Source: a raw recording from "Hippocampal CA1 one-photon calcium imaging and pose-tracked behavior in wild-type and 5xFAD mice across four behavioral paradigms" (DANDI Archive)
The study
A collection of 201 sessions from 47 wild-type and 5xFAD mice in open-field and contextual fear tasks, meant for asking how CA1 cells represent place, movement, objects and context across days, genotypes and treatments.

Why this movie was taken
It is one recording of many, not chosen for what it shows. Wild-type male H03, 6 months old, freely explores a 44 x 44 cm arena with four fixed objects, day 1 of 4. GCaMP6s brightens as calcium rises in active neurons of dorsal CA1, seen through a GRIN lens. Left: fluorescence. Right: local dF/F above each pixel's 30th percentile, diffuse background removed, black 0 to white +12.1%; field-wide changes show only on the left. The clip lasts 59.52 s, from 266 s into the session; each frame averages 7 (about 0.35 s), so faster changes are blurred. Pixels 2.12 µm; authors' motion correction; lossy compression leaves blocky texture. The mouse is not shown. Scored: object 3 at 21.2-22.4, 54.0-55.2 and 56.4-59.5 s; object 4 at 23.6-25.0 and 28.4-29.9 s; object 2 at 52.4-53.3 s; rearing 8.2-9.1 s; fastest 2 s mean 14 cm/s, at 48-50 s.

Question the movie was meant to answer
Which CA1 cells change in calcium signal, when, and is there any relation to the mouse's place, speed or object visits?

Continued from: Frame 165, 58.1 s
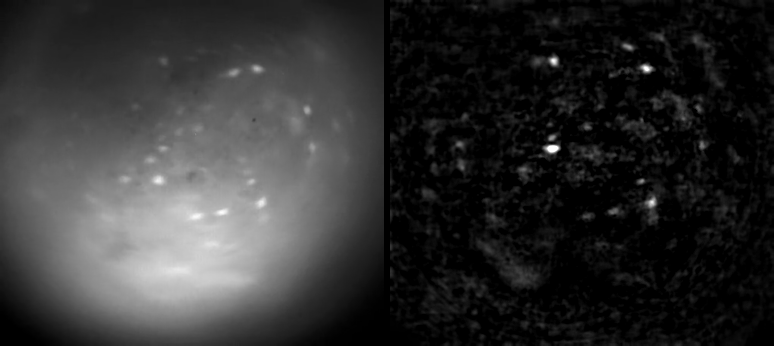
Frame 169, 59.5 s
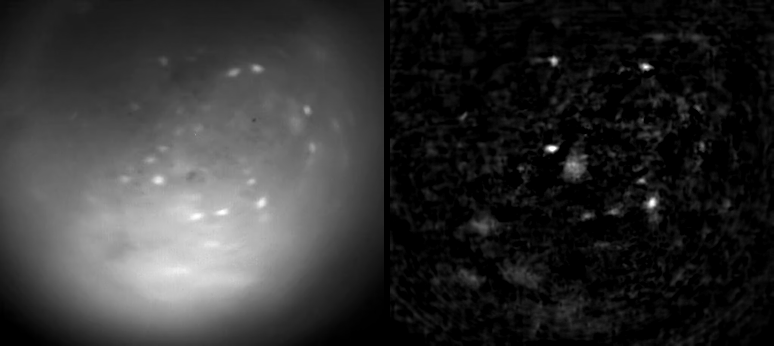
CA1 keeps firing sparsely as the clip ends at object 3, with one soma active again and a new diffuse signal. The lower soma, which had eased by 58.5 s, steps up again at 58.8 s to about 10% dF/F and stays there, probably through further spiking. A broad patch at the edge of the dark central structure rises from 58.8 s, strengthens by 59.2 s and holds to 59.5 s. Its size and soft edges suggest an out-of-focus cell or neuropil, although a small depth shift at that edge could contribute. A weaker patch emerges elsewhere by 59.2 s.

The neuron that burst at object 2 keeps shrinking but still stands out more than six seconds later. Slow decay after a very large calcium load could explain this, with some late spikes possible. Its small companion fades close to baseline by 59.2 s, as a brief burst would. One of the bright pair brightens briefly at 58.1-58.5 s, then dims.

Both new rises begin over two seconds into this visit. One compact cell fired at two of the three object 3 visits but not clearly at this one, so no cell has responded at every visit. Testing place, speed or object coding needs the tracked path and more repeats.

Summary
Pyramidal neurons of dorsal CA1 receive CA3 and entorhinal input and, in other work, many fire in bursts at particular places. Spikes admit calcium, GCaMP6s brightens, and the signal then fades, here halving in about 1-3 s. Over this minute, activity stayed sparse and its members kept changing. One cell led at the start and another by 0.7 s. A central neuron and upper cluster followed at 4-8 s, then weakened around the rearing bout. One of the bright pair and its neighbours fired in staggered bursts at 10-20 s. Single cells flared around the object 3 and 4 visits, and a central group fired between 32 and 42 s before decaying. A diagonal row brightened during the fastest running (48-50 s), with faint linking signals probably from small tissue shifts. The strongest late burst began at 52.8 s, during the object 2 visit, and was still decaying at 59.5 s. Soft patches are probably out-of-focus cells or neuropil. Beneath these cells, diffuse fluorescence rose and fell across the field with running speed.

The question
Partly. The movie shows which cells change and when: the group around the bright pair (12.4 s), the central group (40.4 s), the compact row neuron (49.2 s) and the object 2 burst cell (53.1 s, still raised at 59.5 s).

Speed relates to the field-wide signal: mean raw fluorescence follows the 2 s speed averages (r = 0.72, above every time-shifted control; 0.44 without the 48-56 s bins). The same sign appears in four other recordings (r = 0.34-0.80). Whether neuropil calcium, blood flow, movement or illumination causes it is not shown.

For single cells the relation is unproven. One compact cell switched on about 0.6-0.8 s after the mouse reached object 3 at 21.2 and 54.0 s, but not clearly at 56.4 s, when it was still recovering. Among roughly a hundred active spots, such a match could be chance. No cell followed clearly across both object 4 visits, and the object 2 burst and fastest run each occurred once. Place cannot be judged without the tracked path.

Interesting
1. Close neighbours were active together more than chance: spots 30-70 µm apart correlated above position-shuffled pairs (mean r 0.08 against 0.015), and the excess vanished beyond 70 µm. Shared input could explain this, but so could scattered light or one cell counted twice. Two-photon imaging in freely moving mice found no local clustering of CA1 place fields (PMC12933062), which favours the optical explanation. Confidence that it is biological: low. Test: repeat with two-photon imaging or demixed cell traces.

2. One neuron went from near baseline to saturation in under a second at object 2, then stayed raised for over six seconds. It could be a dense burst, perhaps a plateau potential that forms a new place field. High confidence in the event; low in that cause. Test: check whether it fires at that place on later passes and days.

3. Two neighbouring cells fired together at 0.7-1.1 s and again at 55.6-56.0 s, and stayed near baseline or only weakly raised between. A shared place or input could explain this. High confidence in the pairing, low in the cause. Test: compare the mouse's position at the two moments and on later days.

